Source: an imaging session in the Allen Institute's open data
# A motor cortex neuron that followed the reward it was meant to earn

A mouse can learn within minutes to raise the activity of one neuron in its motor cortex, if that neuron is wired to a device that brings water. In this session the mouse collected water on 69 of 95 trials, which looks like success. Yet the chosen neuron became steadily quieter, and its activity would have earned about as much water had the trials started at random.

The water port was moving mostly on small flickers in the cell's fluorescence, and the cortex was responding to the port. The chosen neuron tended to burst once the port was already close, and again after the water came. Four continuously active neighbours brightened after the port's steps. The session therefore mainly shows the return half of a brain–computer interface: what superficial motor cortex does when a reward draws near with little sign of control by the mouse.

## The circuit and the experiment

The cells lay about 100 micrometres deep in the primary motor cortex of a seven-month-old female mouse, near the top of layer 2/3. This layer combines sensory and other long-range input with local excitation and inhibition, and feeds the deeper neurons that carry motor commands. A virus supplied the calcium indicator jGCaMP8s, which brightens when a neuron fires, without selecting for excitatory or inhibitory cells. The mouse also carried a transgene that gives a second indicator and the light-gated channel ChRmine to neurons that have expressed the glutamate transporter VGLUT2.

Twenty-one hand-picked cells were imaged 58 times a second, through four minutes of rest and 17 minutes of the task. One of them, the conditioned neuron, controlled the port. Each trial began with the port withdrawing and a tone sounding. Whenever the neuron's brightness exceeded a threshold, the port advanced in half-millimetre steps, faster for a brighter signal. Thirteen steps within ten seconds brought it into position, and a lick then released water. Steps followed the neuron's signal within about 0.2 seconds throughout the session.

In published work on this task, the conditioned neuron is chosen for being active but barely responsive to the tone. Its activity roughly doubles by the fortieth trial, mainly in the last second before reward, and success rises, while most neighbours change little (Daie and colleagues, 2026, bioRxiv preprint). That study describes a pole on the port that lets the whiskers sense its approach. Unless another study is named, all numbers below come from this one session. How much training this mouse had already received is not known.

## The conditioned neuron faded

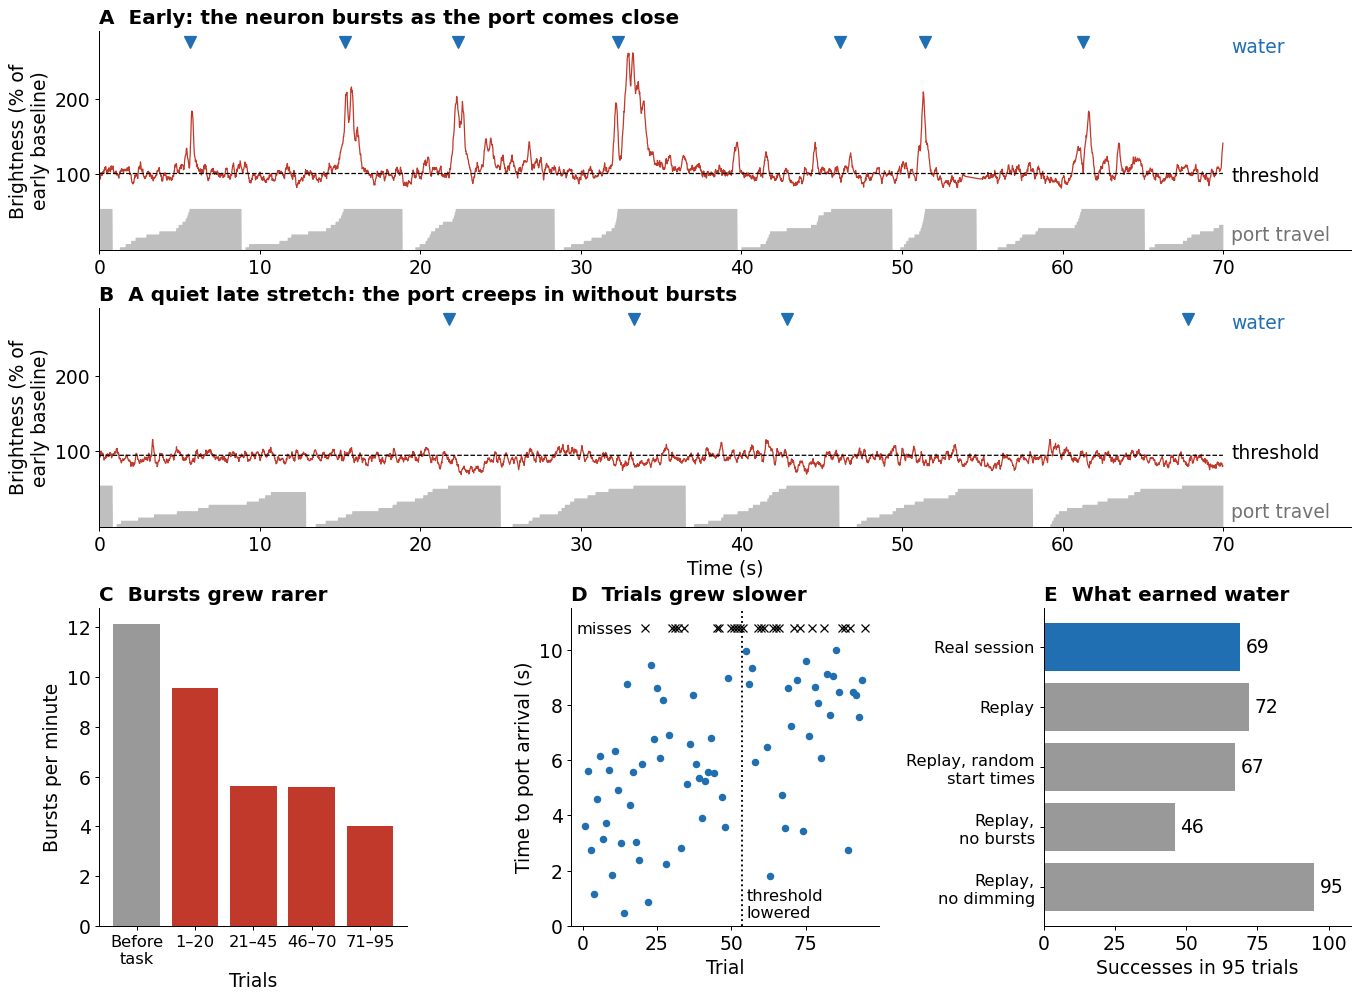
The conditioned neuron was mostly quiet, with occasional bursts, meaning calcium rises at least 30% above its current baseline. At rest before the task it burst about 12 times a minute. It burst 9.6 times a minute in the first 20 trials and 4.0 times a minute in the last 25 (panel C). The typical burst also went from 70% to 48% above baseline, though bursts were too few to be sure they shrank.

The neuron did not save its bursts for the times when they could move the port. Those times made up 67% of the task and held 69% of its burst onsets. It had no reliable response to the tone.

Behaviour worsened alongside (panel D). The first 20 trials all succeeded, in a median of 4.1 seconds. Of the last 25, 17 succeeded, in a median of 8.5 seconds. The mouse had not given up. It collected every available reward, and its rewarded lick typically came within a tenth of a second of the port's arrival, late as well as early.

Some of the fading was shared. Of 15 other cells that fired in discrete bursts, 11 slowed, and the median change was a fall of 17%. The conditioned neuron's fall of 58% was the steepest, although three cells fell further when only very large bursts were counted. Declining arousal or thirst could explain the shared part. The neuron's decline had begun before the task, and a cell picked during an active spell will tend to quieten, so the task need not have caused it.

## Water came without bursts

The threshold initially sat only about 1% above the neuron's baseline, much as in the published protocol. But just before the task the experimenter had made the port nearly five times more sensitive, so small fluctuations were enough to bring it in. These probably mix photon noise, light from surrounding axons and dendrites, and perhaps isolated spikes. Of 1,128 steps, 69% occurred outside any burst, rising to 84% in the last 25 trials. Sixteen of the 69 rewards came on trials with no burst at all, including 8 of the last 17.

Replaying the neuron's signal through a model of the port shows what mattered (panel E). The replay reproduces the real trial durations closely (correlation 0.98) and gives 72 successes. With trials started at random nearby moments it gives 67, with a chance range of about 59 to 75. With every burst removed it still gives about 46. Bursts did help: without them the early trials would have taken 7.4 seconds instead of 4.1.

Dimming largely explains the failures. The neuron's baseline fell by 10% and that of the other cells by 9%, probably through bleaching or a loss of image quality, since the estimated focal depth stayed steady. The signal sank away from the threshold, which the experimenter lowered by 7% at about trial 54. With the dimming removed, the replay succeeds on all 95 trials, even at the original threshold and despite the rarer bursts.

A reasonable guess is that this arrangement gave the circuit little to learn from. Reinforcement strengthens activity that makes reward more likely. Here water often came without bursts, and it became scarcer for a reason the mouse could not control.

## Bursts came more often with the port near

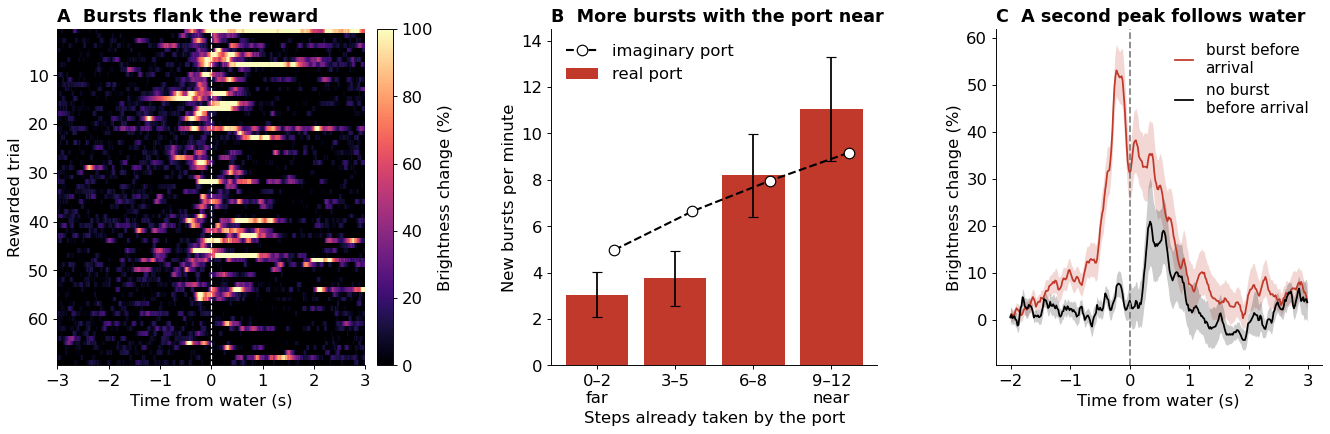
The neuron's bursts clustered tightly around reward (panel A; shading and error bars in the figures are standard errors). Much of the clustering before water is inevitable, because a burst pushes the port home and so ends the trial. The more telling question is where the port stood before a burst began.

With the port still far away, within its first two steps, the neuron started about 3 bursts a minute. After nine or more steps it started about 11 a minute (panel B). The gradient appeared in both halves of the session, and time since the tone added nothing once the port's position was known.

A cell that is briefly more excitable will both advance the port and burst, which mimics part of this result. For an imaginary port, driven by the same signal from random starting times, the rate also rose, from about 5 to 9 a minute. The real gradient was steeper, largely because the cell was unusually quiet while the port was far. Chance matched it about once in a hundred tries. With only 66 bursts behind it, the evidence is moderate.

One possibility is positive feedback through the outside world: flickers bring the port closer, its closeness excites the neuron, and the burst finishes the approach. The excitation could come from whisker touch or from preparing to lick, since the mouse was already licking before the port arrived on 38 of the 69 rewarded trials. Away from the moments around licking, the neuron's average brightness barely depended on distance, which leans towards preparation. A final push by the mouse, practised on earlier days, would look the same.

## The neuron fired again after the water

The neuron's average activity had two peaks, about 0.2 seconds before the water and 0.3 seconds after it (panel C). The second could not have earned anything.

Nor was it simply the tail of the first. On 24 trials the port arrived with no burst in the preceding second. On 11 of these the neuron burst within about a second of the water, where its usual rate predicts two.

Licking alone may be a weaker trigger. Starting from a quiet state, the neuron burst promptly after 14 of 31 rewards, but after only 4 of 20 bouts of licking at a port that was still dry. That difference falls short of significance, so water and mouth movement cannot be separated here.

Reward responses are known in motor cortex. In one conditioning study, pyramidal neurons responded strongly to a novel reward and habituated over a week of training (Lee and colleagues, 2022, eLife). Whatever its source here, the response means that activity near reward is weak evidence that an animal is controlling a cell.

## Four cells were always busy, and busy together

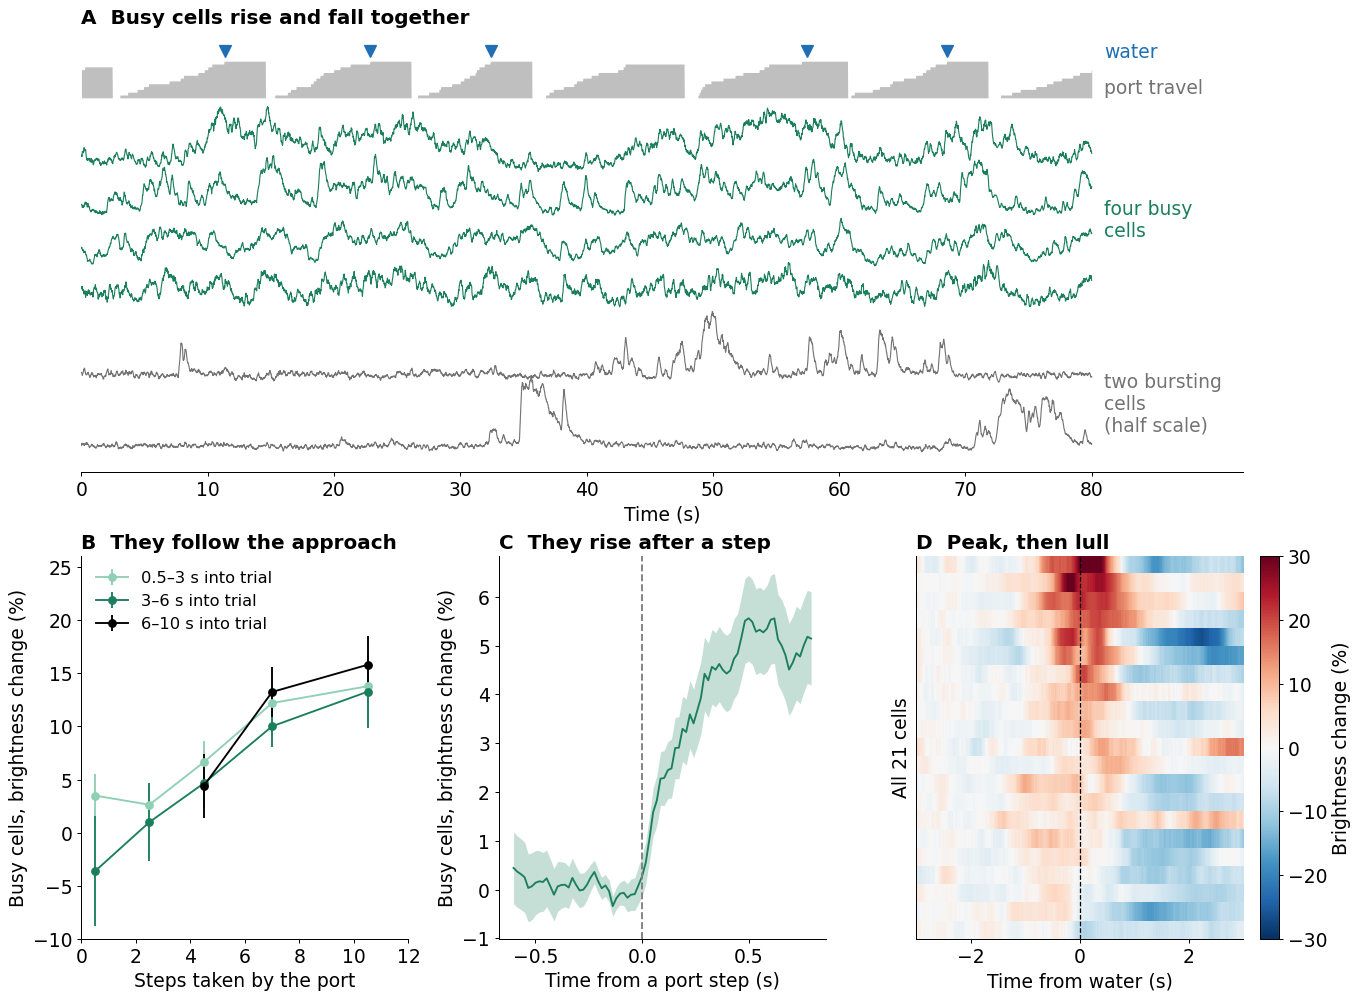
During the task the 21 cells fell into two distinct kinds. Sixteen, including the conditioned neuron, rested at a flat baseline between bursts. The other five fluctuated continuously, spending about as much time high as low.

Four of those five rose and fell together (panel A). Their average pairwise correlation was 0.41 during the task and 0.29 at rest. The bursting cells were nearly independent in the task, averaging 0.04, and the conditioned neuron's correlation with any other cell was then at most 0.14. The four were not one cell measured repeatedly, because their frame-to-frame noise was independent. The fifth busy cell did not follow them, which argues against a shared background glow as the cause.

The task engaged this group. All four were brighter in its first four minutes than at rest, by 16% to 71%. Over the same interval 13 of the 16 bursting cells became dimmer, although two brightened by about half or more.

A plausible guess is that the busy cells are inhibitory interneurons. In whisker sensory cortex, superficial excitatory neurons fire rarely compared with inhibitory ones, and parvalbumin interneurons fire fastest and respond strongly to touch (Kiritani and colleagues, 2023, PLoS One). Sustained firing would blur into this kind of continuous calcium signal, and shared inputs would make the cells move together. No marker confirms their identity, and four hand-picked cells out of 21 says nothing about how common they are.

## The busy cells tracked the approach

Because the port crept in at a different pace on each trial, its progress can be told apart from the passage of time. The four busy cells were about 12% brighter with the port near than far, at the same time since the tone and away from licking (95% interval, 7% to 19%). Early, middle and late parts of a trial gave nearly the same curve (panel B). The effect was similar in both halves of the session, so this signal persisted while the conditioned neuron faded.

It survived allowing for measured brain movement and for the conditioned neuron's own signal. But an imaginary port produced a 4% effect, occasionally as large as the real one, so some of it may reflect shared slow changes in state. Seven of the 20 neighbouring cells showed the trend individually, three busy cells and four bursting ones, though at most one clearly exceeded what the imaginary port produced.

The order of events is clearer evidence. Around 376 isolated steps that occurred without a burst, the busy cells were flat beforehand. They began to brighten within about a tenth of a second afterwards and had gained about 5% by half a second (panel C). Similar flickers at rest or between trials, which moved no port, brought no rise. The busy cells were following the port.

They did not hold a fixed record of its position. When a trial timed out and the port simply stopped, they dimmed by 7% within two seconds. They dimmed by a similar 6% when the port happened to stall mid-trial, so there was no sign of a special failure signal. One of them also brightened by 16% at the start of trials, beginning as the port withdrew and before the tone.

The simplest mechanism is that each movement of the port delivers a pulse of input, which adds to the fading remains of earlier pulses. The slow decay of calcium would supply some of that summation. The input could be touch, the sound of the motor, or the mouse's own whisking in response.

## Reward brought a peak and then a lull

Around the moment of water, 9 of the 21 cells were reliably brighter than they had been two to three seconds earlier, and one was dimmer (panel D). Between 1.25 and 2.5 seconds after the water, nine cells were reliably below that earlier level and none was above it. The lull arrived as the bout of licking ended, typically 1.6 seconds after the reward.

Most of this dip was common to the field: a dimming of about 5%, present even between bursts, which only two cells reliably exceeded. It may reflect fading background glow or movement, since the brain shifted slightly during drinking and larger sideways shifts went weakly with deeper dips. But abrupt calcium rises, which either should disturb less, followed the same course. In the 15 bursting neighbours they went from 6.9 per cell per minute during the approach to 9.4 at reward, then fell to 4.9.

Activity thus rose as licking began and fell as it ended, so these cells may follow the mouth as much as the water. The busy cells dimmed about as much as the rest. If they are inhibitory, they give no sign that a surge of inhibition causes the quiet.

## Light drove a quarter of the cells, and one cell stopped bursting

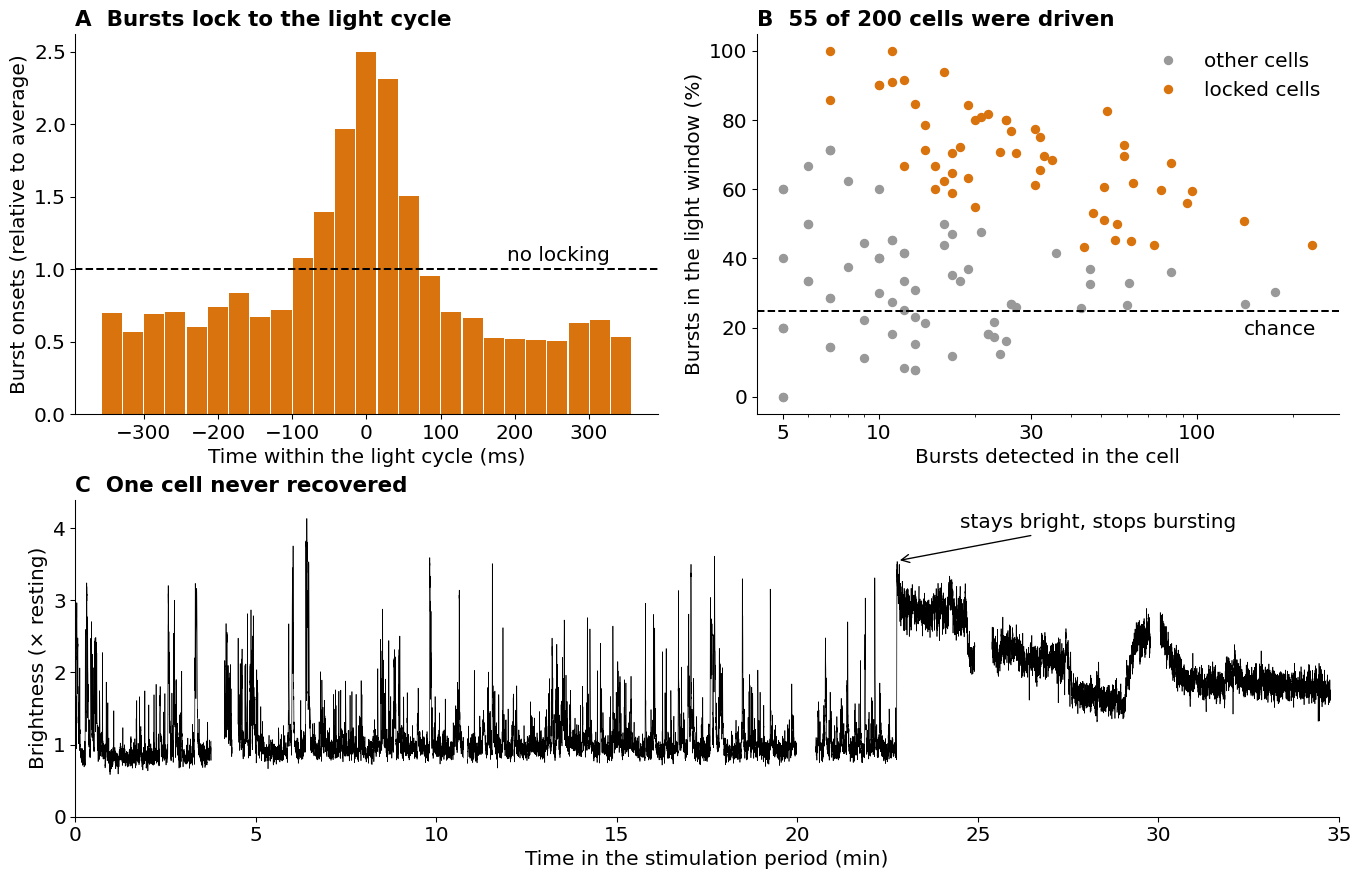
About 18 minutes after the task, a second laser began stimulating small targets, one pattern every 0.72 seconds for 35 minutes. Two hundred cells were followed, not including the conditioned neuron. The available data preserve the rhythm of stimulation but not its exact timing or the order of targets, so they show which cells responded and cannot show who connects to whom.

Bursts locked to that rhythm (panel A). A window of about 140 milliseconds around their peak, holding 25% of the usable recording, contained 48% of 3,633 burst onsets. Fifty-five of the 200 cells were individually locked, including 52 of the 98 that had at least ten detectable bursts (panel B). No cell was locked to the opposite half of the cycle. Dim or quiet cells could easily have been missed, especially late on: the field dimmed by about a quarter, and detected bursts became four to five times rarer.

The locked bursts typically more than doubled a cell's brightness and decayed over hundreds of milliseconds, unlike a brief field-wide brightening, under 2%, that may be stray light. A typical locked cell gained about 15 bursts, and each pattern was delivered about 15 times, which suggests direct activation through ChRmine. About half the locked cells repeatedly burst on the same cycles as another. Seven such pairs shared their noise and may be one cell seen twice; the others suggest that a pattern often reached several cells, by light or through synapses.

One cell behaved differently (panel C). It had burst 174 times in the first 23 minutes, without locking to the light. Then, in about a tenth of a second, its brightness nearly tripled. For the remaining 12 minutes it wandered between about one and a half and three times its old level and gave no further detectable bursts. The rest of the field did not change at that moment, and the brain barely moved.

The cell appears to have lost control of its internal calcium. The jump fell within the response window, so laser injury to its membrane is a plausible cause, although one event in four would fall there by chance.

## What this session adds

In this patch of motor cortex, the clearest task signals accompanied the port's approach and the drinking that followed. A continuously active group followed the steps, sparse cells joined in near arrival, and activity subsided after drinking. The conditioned neuron took part in that sequence and finished many trials, but showed no learned increase.

This is one mouse on one day, and it does not contradict the learning seen across many sessions. The signals include light from surrounding tissue, and whisker movements, posture and arousal were not measured here. The mouse sat in a tube, and cell positions were unavailable, so neither running nor distance between cells could be examined. The session does suggest a test: with a port that flickers alone cannot bring home, a neuron like this should begin to burst while the port is still far away if the mouse learns to control it.

